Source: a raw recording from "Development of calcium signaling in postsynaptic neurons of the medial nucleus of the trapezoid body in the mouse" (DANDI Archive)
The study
The authors image calcium in neurons of the medial nucleus of the trapezoid body (MNTB), an auditory brainstem relay in which each neuron is driven by a giant glutamatergic synapse, the calyx of Held. Slices come from mice aged one day to three weeks, spanning hearing onset at about day 12, and receive transmitter receptor agonists or trains of electrical stimuli.

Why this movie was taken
It is one of many recordings made to compare calcium signalling across ages; it was not chosen for what it shows and may be uneventful. Slice from a female mouse, postnatal day 7, stimulated electrically at 50 Hz; stimulus times are not stored. Widefield fluorescence of GCaMP (brighter when calcium rises). Left: fluorescence, fixed contrast, not corrected for bleaching. Right: dF/F against each pixel's running 40 s median after removing a linear trend, lightly smoothed, background not subtracted; black -1.7%, dark grey no change, white +5.1%. Slow or sustained changes are suppressed there. Paired light and dark edges suggest tissue movement; horizontal bands or uniform shifts may be optical. Motion is uncorrected. 120 frames, about 2 s apart, 0 to 238.4 s; every second raw frame, pixels binned 4x4. Scale not recorded; orientation may be rotated or mirrored.

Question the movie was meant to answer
Does calcium in MNTB cells change during 50 Hz stimulation at this age, and if so when, where and in how many cells?

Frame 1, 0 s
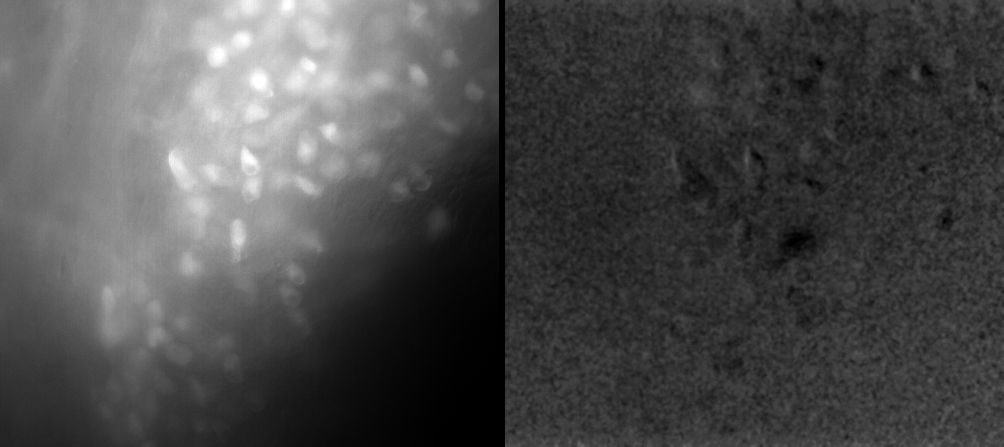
The MNTB holds principal neurons that turn excitation from the opposite ear into glycinergic inhibition. Each is driven mainly by one calyx of Held, the ending of a globular bushy cell axon from the contralateral cochlear nucleus. At day 7, before hearing onset, other work shows calyces already formed but still maturing, with slow glutamate currents and substantial NMDA receptor input. A 50 Hz train should therefore make a connected neuron fire, letting calcium in through voltage-gated channels and NMDA receptors, while pumps, exchangers and mitochondria clear it. GCaMP sums that balance over seconds, so single spikes will not be resolved here. Only cells whose input axons are recruited should respond.

The slice now appears to be at rest. Dozens of compact GCaMP-expressing somata crowd a diagonal band, some with dimmer centres that are probably nuclei excluding the indicator. Their brightness reflects expression and depth as well as resting calcium, so bright cells are not necessarily active. No soma shows a clear calcium rise in dF/F. Several carry paired light and dark edges, suggesting slight tissue movement. One more uniformly dark patch among the lower cells lies below its running median; it may be a cell at lower calcium now than in the coming seconds, though drift could also explain it.

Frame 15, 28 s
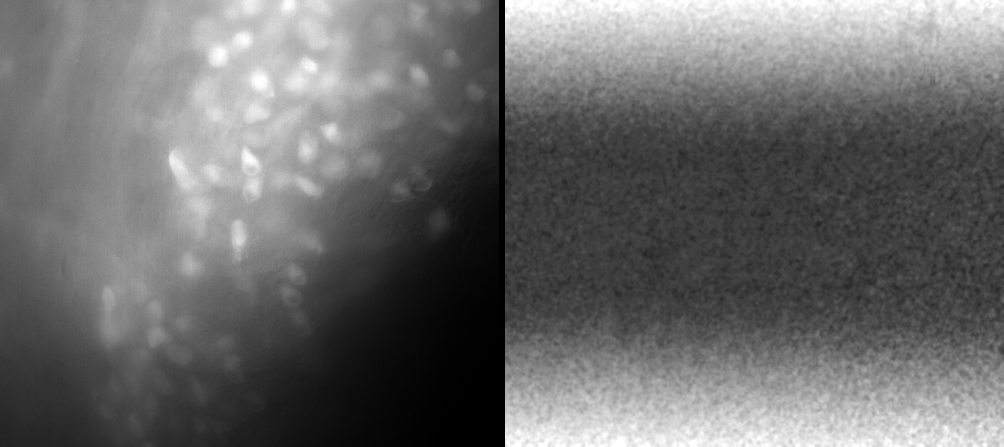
Most MNTB neurons stay near their calcium baseline over these 28 s, and none shows the quick rise and decay expected of a driven train. A few instead brighten slowly against their surroundings, a change that dF/F against a running median largely hides. A soft source beside the weakly labelled edge, the low patch noted at the start, gains about 1.3% within 20 s. One ringed neuron below the central group gains about 1% by 28 s, and a blurred central soma starts a similar climb after 20 s.

These rises differ in timing and are soma-sized, while the fibre-rich tissue stays level. Slow calcium entry into individual cells is therefore plausible, though a gradual focus change could contribute because the slice is settling at the same time.

The strong bands at 28 s cross somata, fibre-rich tissue and the nearly unlabelled area alike, and they reversed sign within seconds, so they are optical. They could mask small responses in the uppermost and lowermost cells. Most paired edges faded by 14 s as the tissue settled.

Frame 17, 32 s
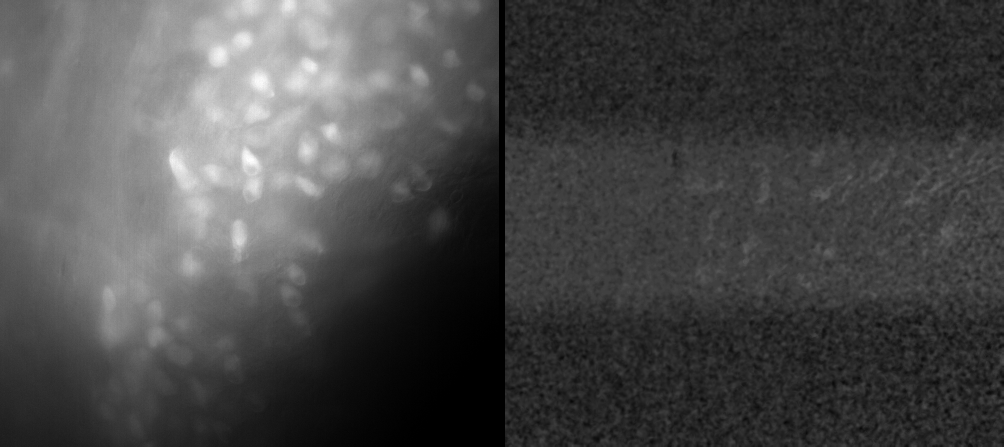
Several MNTB neurons in the middle of the nucleus now carry faint marks in dF/F, and slight tissue movement explains most of them better than calcium entry. At 32 s the marks are thin crescents along the same flank of several somata rather than filled cell bodies, and similar fine streaks cross the weakly labelled tissue beside the nucleus, where few cells could respond. Calcium spreading through a driven soma should instead brighten most of its cytoplasm.

Underneath this shift, two cells continue a slow gain in brightness over their surroundings: a blurred soma in the central group and one of the ringed neurons below it. Each has risen by more than 1% since the start, too gradually to stand out against a running median. A sustained rise in calcium is the simplest reading, although focus drift is not excluded. The elongated neuron has a dark edge on one flank, but its overall brightness relative to its surroundings has not changed, so its calcium has not visibly fallen.

The outer bands again reversed together across cells and background, so the uppermost and lowermost neurons still cannot be judged.

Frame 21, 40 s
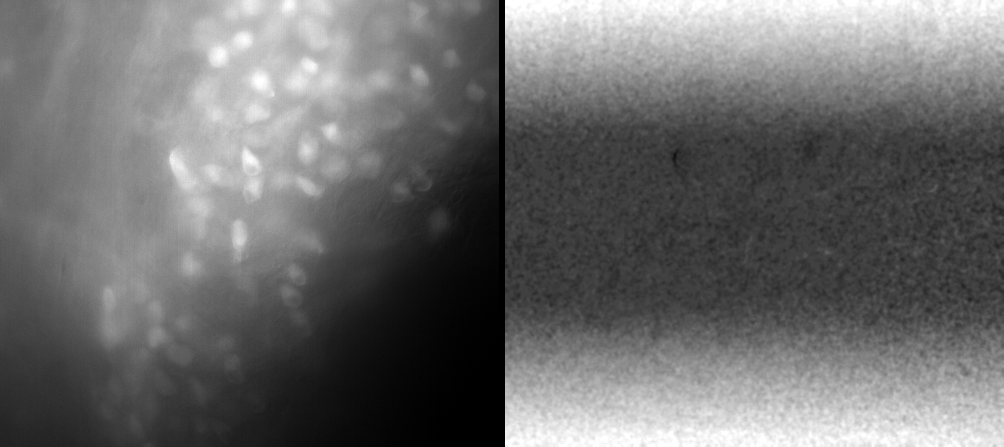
Several MNTB neurons now show slow, cell-specific gains in brightness, while no neuron gives the brisk response expected of a train. The crescents seen at 32 s persisted to 38 s without filling the somata, then largely faded by 40 s, which favours a small, partly reversed tissue shift for those marks.

The soma low in the central group that showed a faint ring around its dim centre at 36 to 38 s is different. It has brightened steadily against its surroundings since about 20 s, by roughly 1.5%, as a cytoplasmic calcium rise around a GCaMP-poor nucleus would. The blurred central soma has gained nearly 2% over the same period, and a soft cell toward the fibre-rich edge is beginning to rise. A focus change could contribute, but cells beside them do not share the rise.

Another neuron, higher in the nucleus, lies below its running median as a filled patch from about 36 s. Its own brightness has barely changed since the start, so it has not lost calcium; the median is probably raised by a higher level still to come. The intense outer bands at 40 s are optical and hide any response there.

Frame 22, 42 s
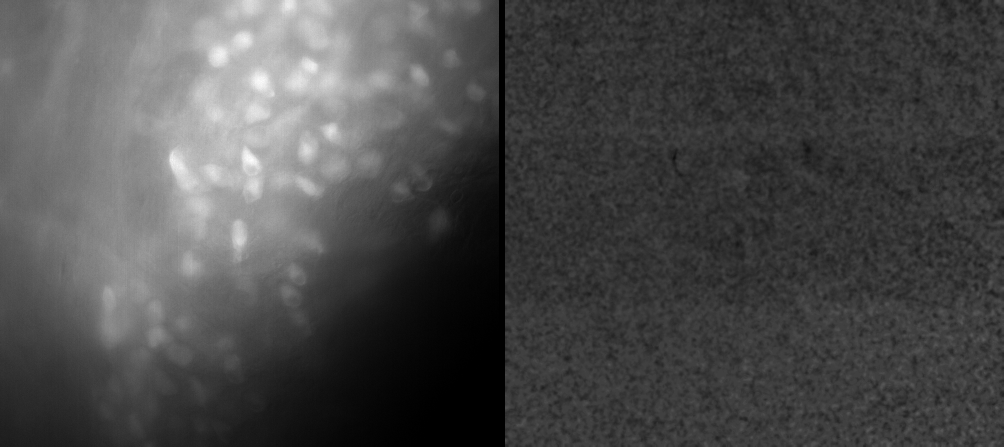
The MNTB neurons show no sign of a train response, and with the optical bands gone the uppermost and lowermost somata can be included in that reading. A strong response peaking around 40 s should have left a residue while pumps and exchangers cleared the calcium, so none probably occurred there, although a small or very brief one could have been missed.

The slow rises continue beneath this quiet. The ringed soma low in the central group is no longer distinct in dF/F, yet it remains about 2% brighter against its surroundings than at the start, so its rise has been sustained and the running median has caught up with it. The blurred central soma is also still brightening.

The higher neuron that lies below its median stays dark as a compact patch while the bands vanish around it, so the effect is local to that cell. Its brightness has not fallen, so this is not a calcium decrease; more likely its running median already includes a higher level. The elongated neuron's thin dark edge may have the same origin, because its own brightness has held steady, though a slight displacement is also possible.

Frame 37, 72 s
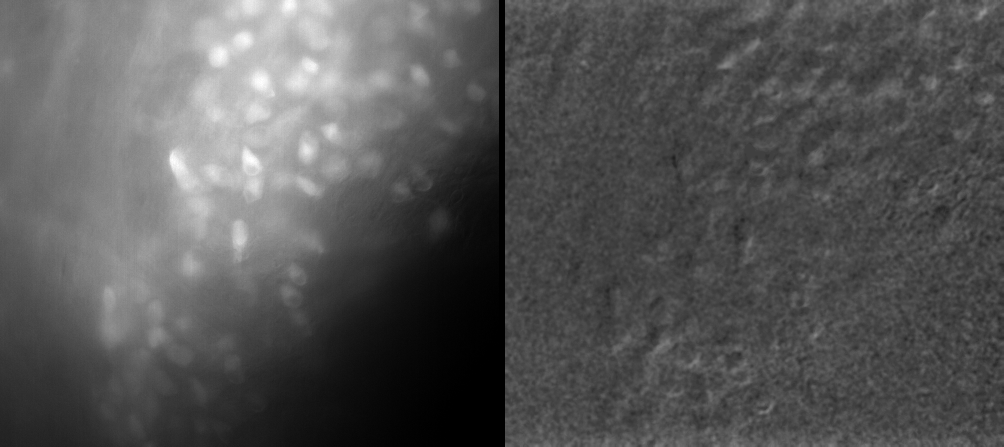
Several central MNTB neurons have gradually raised their GCaMP signal since about 45 s, one after another, while the tissue also moves. The elongated neuron brightens against its surroundings by 2 to 3%. The higher neuron that lay below its median at 42 s gains nearly 3%, which shows that its earlier dark patch preceded a rise rather than marking a fall. Another soft source between the two follows by about 2%, starting later. Each rise takes 20 to 30 s and none has yet reversed, quite unlike the seconds-long transient of a train. Cell-by-cell calcium loading fits this staggered pattern; slow refocusing may add to it, since the slice is drifting.

The faster marks are mechanical. From about 62 s, light flanks appear on many somata in the upper and lower nucleus, and by 72 s several are paired with dark edges. Fine relief also crosses the weakly labelled tissue beside the nucleus.

A few lower neurons had bright rims around dim centres at 68 s, but by 72 s these were fainter and one-sided, favouring movement. Strong optical bands from 48 to 62 s could have hidden small responses in the outer cells.

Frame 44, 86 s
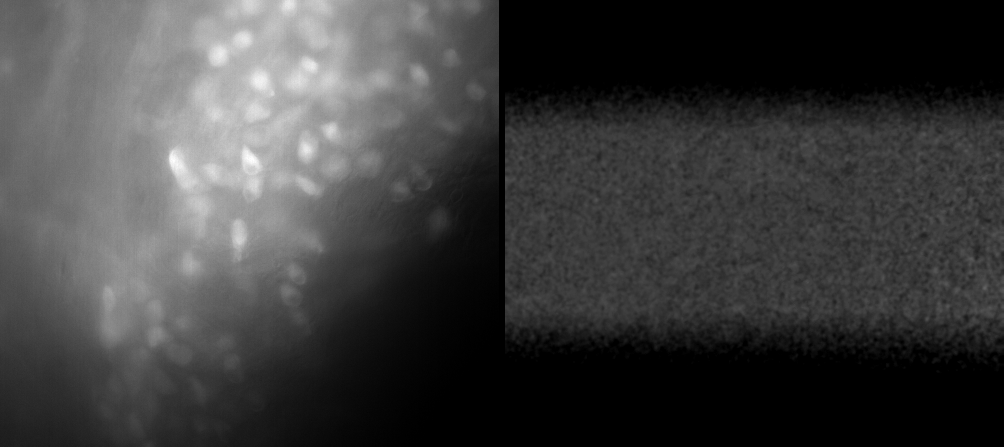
The slow rises in the central MNTB neurons level off without reversing. The elongated neuron, the higher neuron that brightened after 42 s and the soft source between them gain their last fraction of a percent by about 80 s and then hold, as cells with lastingly raised calcium would. No neuron shows a quick rise and decay that would mark a train.

The flanks and rims on the upper and lower neurons weakened together by 74 s and were nearly gone by 76 s, along with the relief in the weakly labelled tissue. Calcium clearance could also take a few seconds, but this shared fading across cells and surroundings better fits the slice settling, and it weakens the case for a response in the ringed lower neurons.

At 82 to 84 s the elongated neuron regains a faint light flank with a dark edge beside it, in the opposite order to 72 s. That reversal suggests a small shift the other way, and similar thin streaks mark other elongated somata.

By 86 s these marks are indistinct. Dark optical bands hide the upper and lower cells, so a response there cannot be excluded at this moment.

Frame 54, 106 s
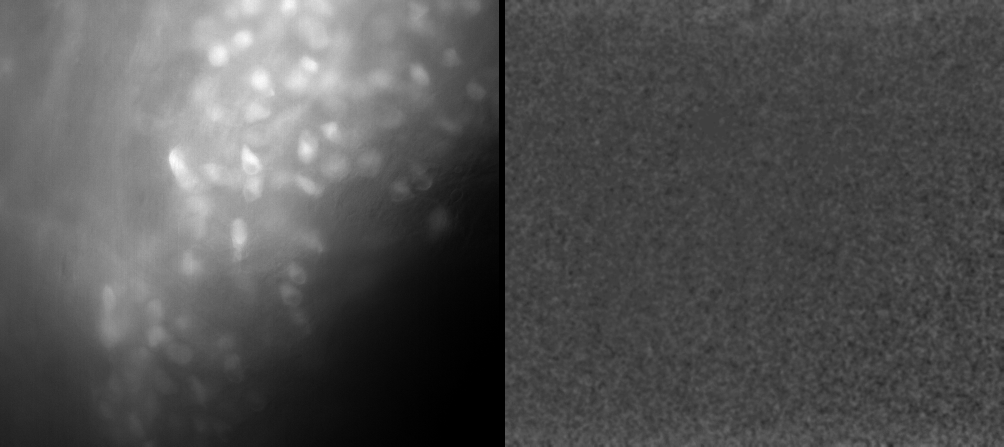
One source in the lower MNTB has a brief, real brightening, the clearest transient so far. A soft, filled patch appears just beyond the lower end of an elongated neuron of the lower group at 94 s, peaks at 96 to 98 s at nearly 1% above its surroundings, and is mostly gone by 100 s. It has no paired dark edge, nearby somata show no matching flanks, and the slice is almost still, so tissue movement does not explain it.

Its blurred outline suggests a source below focus, perhaps a neuron, dendrite or glial cell. Recruiting a single calyx could excite just one neuron, but spontaneous activity or passing fluorescent material would look similar.

Two other soft sources change differently. One near the fibre-rich edge of the upper nucleus and another among the central cells on the opposite side start to brighten slowly from about 90 to 95 s and are still climbing at 106 s, resembling the earlier sustained rises. The faint streaks on central cells at 90 s had nearly gone by 92 s, fitting a small shift. No upper or lower soma takes part in a broad population response.

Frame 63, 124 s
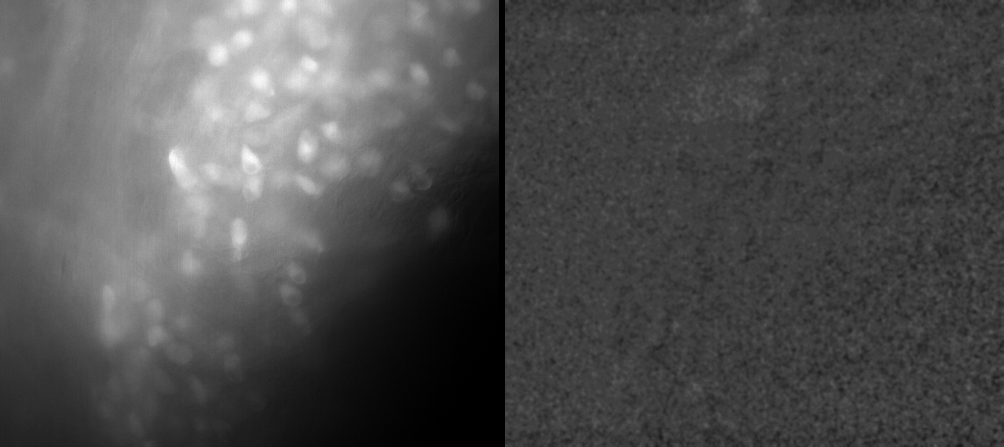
A local patch of the upper MNTB raises its GCaMP signal abruptly, the first event here to involve several neighbouring sources. At 120 s a faint lightening appears among the upper somata; by 122 s one soft spot between two visible cell bodies has reached about 0.9% above its surroundings, and at 124 s it holds while the patch looks broader. It is filled, lacks a dark partner and appears while the slice is nearly still, so movement does not explain it.

The breadth comes from neighbours. A blurred soma at the fibre-rich side of the upper nucleus starts to brighten at about 120 s. A soft source just below it has been climbing since about 95 to 100 s, and a cell at the upper limit of the field since about 112 s. The cluster therefore mixes one fast onset with slower rises, some of which began earlier.

Recruitment of a small bundle of calyx axons could explain the fast onset, as could spontaneous activity or glia. The slower rises resemble the sustained ones seen in central cells. The central and lower neurons show no matching jump.

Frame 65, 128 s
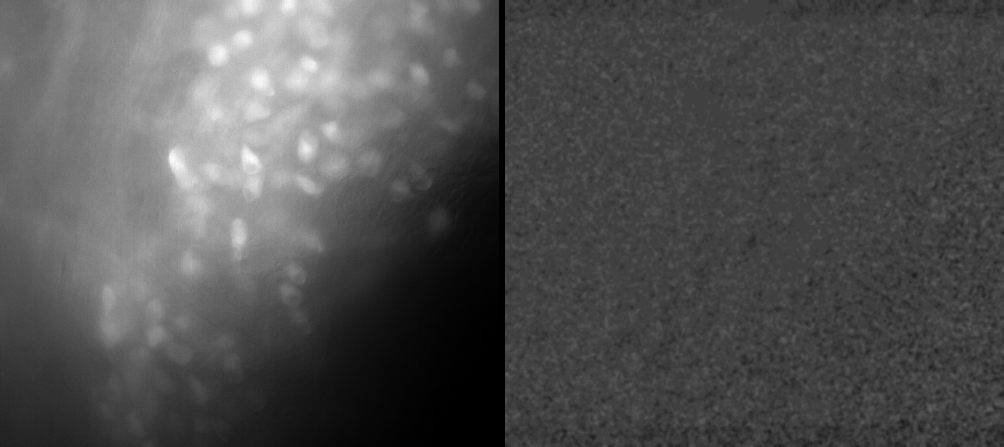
The upper MNTB cluster now separates into a fading transient and rises that continue. The soft spot that jumped at 120 to 122 s has fallen to about half its peak by 128 s, as pumps, exchangers and mitochondria could achieve over a few seconds, but a residue remains. Its neighbours have not returned. The blurred soma at the fibre-rich side holds its small gain, the source below it is nearly 2% brighter than at 106 s, and the cell at the upper limit of the field is still climbing, past 3%.

The patch is no longer visible in dF/F because the running median follows these slower rises, so its absence there does not mean a return to baseline. The slice is almost still, and adjacent somata do not share the change, which makes movement an unlikely cause. Dark optical bands covered most of the upper and lower cells at 126 s.

No broad response accompanies the cluster: the central neurons, visible throughout, show no quick filled rise, and the lower neurons are quiet at 128 s. If a train arrived near 120 s, it reached few cells; the fast spot is then the best candidate for a driven one.

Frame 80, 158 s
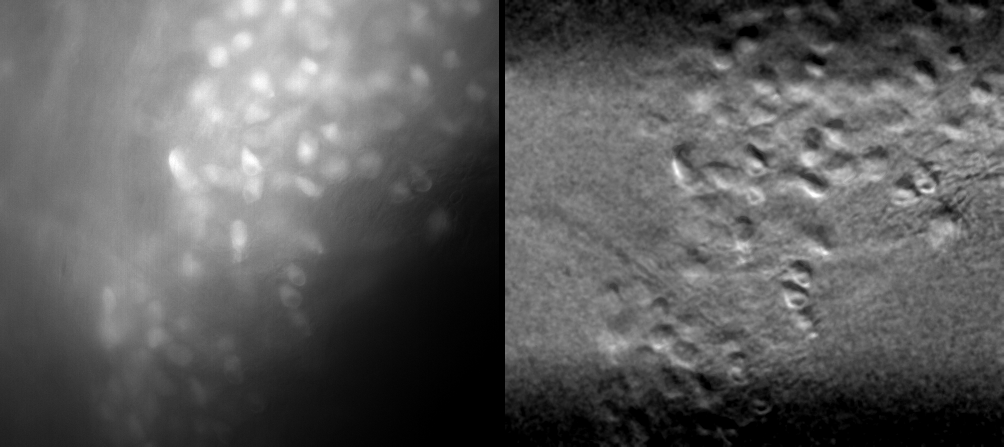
One upper MNTB cell now undergoes the strongest calcium-like rise so far, before the slice moves. The blurred soma at the fibre-rich side, which began to brighten around 120 s, climbs steadily to about 5% above its surroundings by 150 s and stays there. It is filled, has no dark partner and becomes plainly visible as a new bright soma in the raw fluorescence. Because it climbs over 30 s while the slice is still, lasting calcium loading fits better than movement or a brief train response. The source below it reaches a plateau near 2%, and the fast spot beside it settles to a small residue before edging up again.

From 152 s the slice shifts. Many somata carry paired edges, and by 158 s these are much stronger and turned, with dark at one end of the elongated cells and light at the opposite end. The fibrous tissue beside the nucleus shares this relief, so the tissue has moved in a second direction. Cells and fibres also brighten together by 1 to 2% from 148 to 158 s, which is not cell-specific.

Bath flow, electrode drift or tissue relaxation could cause the shift. Modest new responses could be hidden in it.

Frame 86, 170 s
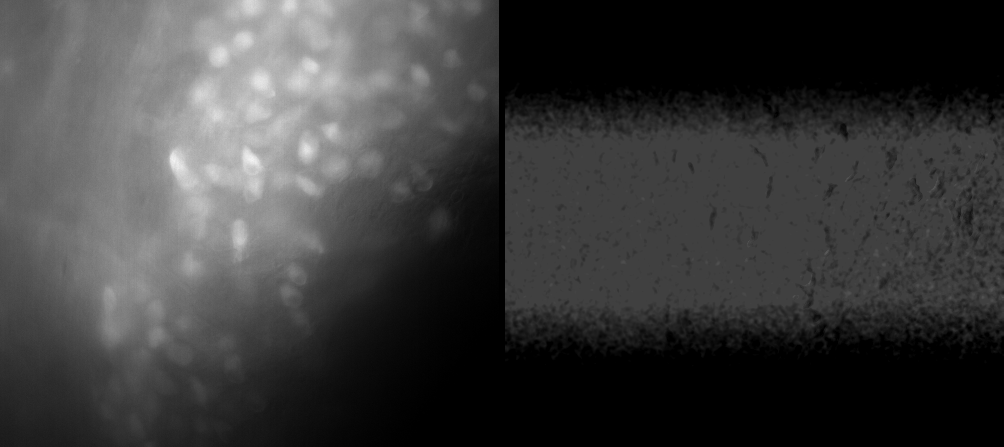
The newly bright upper soma keeps its raised GCaMP signal, and another cell starts to follow it. The soma stays about 5% above its surroundings through 170 s, so calcium, if that is the cause, is not being cleared. A second, soft source between the upper and central groups, barely rising at 150 s, reaches roughly 2% by the end of this interval. It brightens while sharply focused neighbours do not, which favours a cell-specific change, although the recent shift makes a focus contribution possible.

The field as a whole dims by about 4% from 158 to 170 s, fibres and somata alike, so this is optical or focal rather than a fall in calcium. The paired edges weaken together and are nearly gone by 168 s, which does not prove that the slice moved back. From 164 s most cells and background collapse to the same featureless level, as expected when the running median follows a steady change and cancels it; slow calcium changes are cancelled in the same way.

One central soma that looks like a filled dark patch at 162 s sits near its own median among brighter surroundings. At 170 s dark bands hide the uppermost and lowermost neurons in dF/F.

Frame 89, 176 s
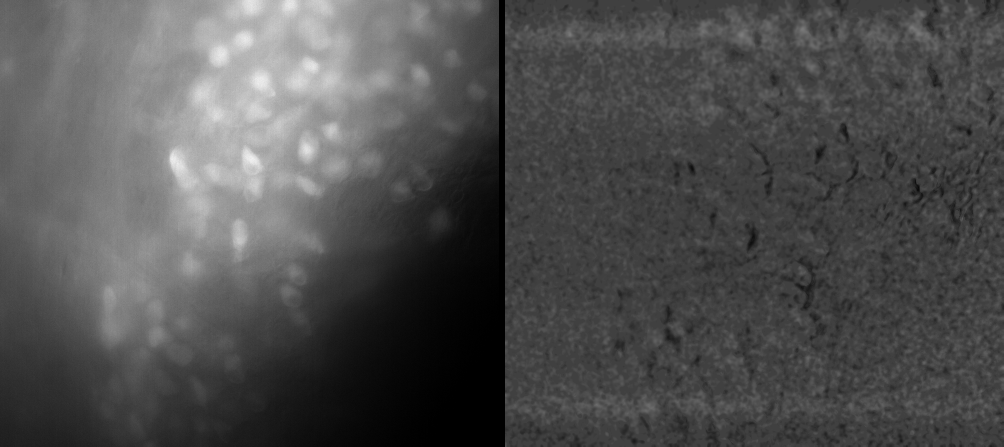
The soft source between the upper and central MNTB groups continues its slow rise, approaching 3% above its surroundings, while the upper soma that brightened earlier stays raised. No cell shows a fast rise and decay. The site of the 120 s jump is also climbing again, slowly and without an abrupt onset. Lasting calcium loading in scattered cells would look like this; a synchronous response to a train would not.

The slice is drifting again. From 172 to 176 s, thin dark slivers strengthen along the flanks of many somata, including the elongated central neuron and the two ringed neurons below the central group. Matching relief grows in the weakly labelled tissue beside the nucleus. A fall in calcium should dim whole cell bodies, so a shift or refocusing fits better.

At 176 s several of the uppermost neurons carry soft light patches about the size of somata. A light optical band crosses the same region and extends beyond the nucleus, and these somata do not gain brightness relative to the tissue around them. Movement, refocusing and the band therefore explain the patches better than calcium entry.

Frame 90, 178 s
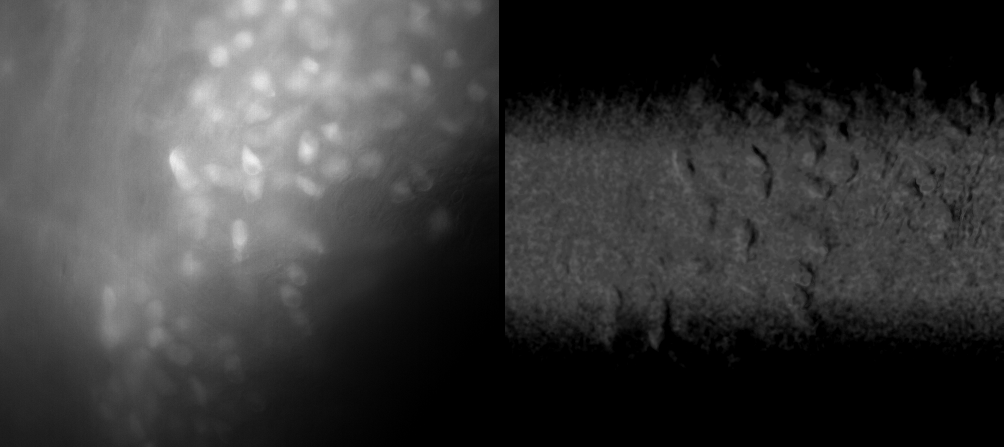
The MNTB neurons show no fast response, and the drift that renewed the edges at 172 s is continuing. The elongated cells and several neighbours carry a faint light flank facing the fibre-rich tissue and a dark crescent on the opposite flank. Two lower neurons share this polarity. Calcium entry would have no reason to favour one flank in so many cells, so displacement explains the pattern. It marks position relative to a running window, however, and since about 160 s the tissue has crept slightly away from the fibres, with only a small momentary return at 178 s. The edges therefore do not show a sustained shift toward the fibre-rich tissue.

The sustained signals persist beneath this. The soft source between the upper and central groups is about 3% brighter against its surroundings than before its rise, and the upper soma remains near 5%, though the running median hides both.

A dark optical band covers the uppermost neurons and background alike, so the loss of their patches is not evidence of calcium clearance. The lowermost neurons are hidden too.

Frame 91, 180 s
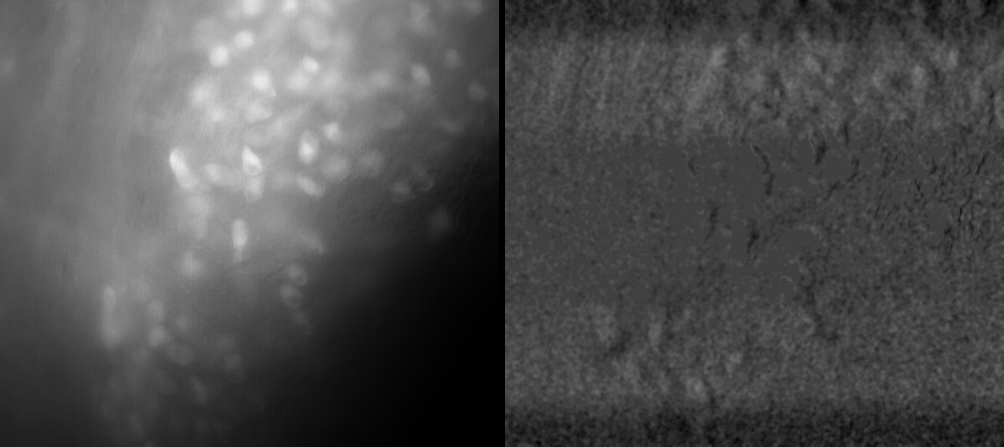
The MNTB neurons still show no fast calcium response, while the slow cell-specific signals are maintained. The upper soma and the source between the upper and central groups stay raised against their surroundings by about 5% and 3%.

With the dark optical bands gone, soft, roughly soma-sized light patches again lie among the uppermost neurons, as at 176 s. The neighbouring fibre-rich tissue carries similar light and dark streaks within the same light band, and these somata have not become brighter than the tissue around them. A focus change or a shared optical change is therefore more likely than calcium held up through the hidden interval. Light patches on several lower neurons are less certain, and one still has a dark edge beside it.

The light flanks on the central neurons have nearly gone while weaker dark slivers remain. This does not mean the drift has ended, because the tissue has crept slightly farther from the fibres than at 178 s. Much of the surrounding tissue is flat at its running median, so slow calcium changes are suppressed in dF/F.

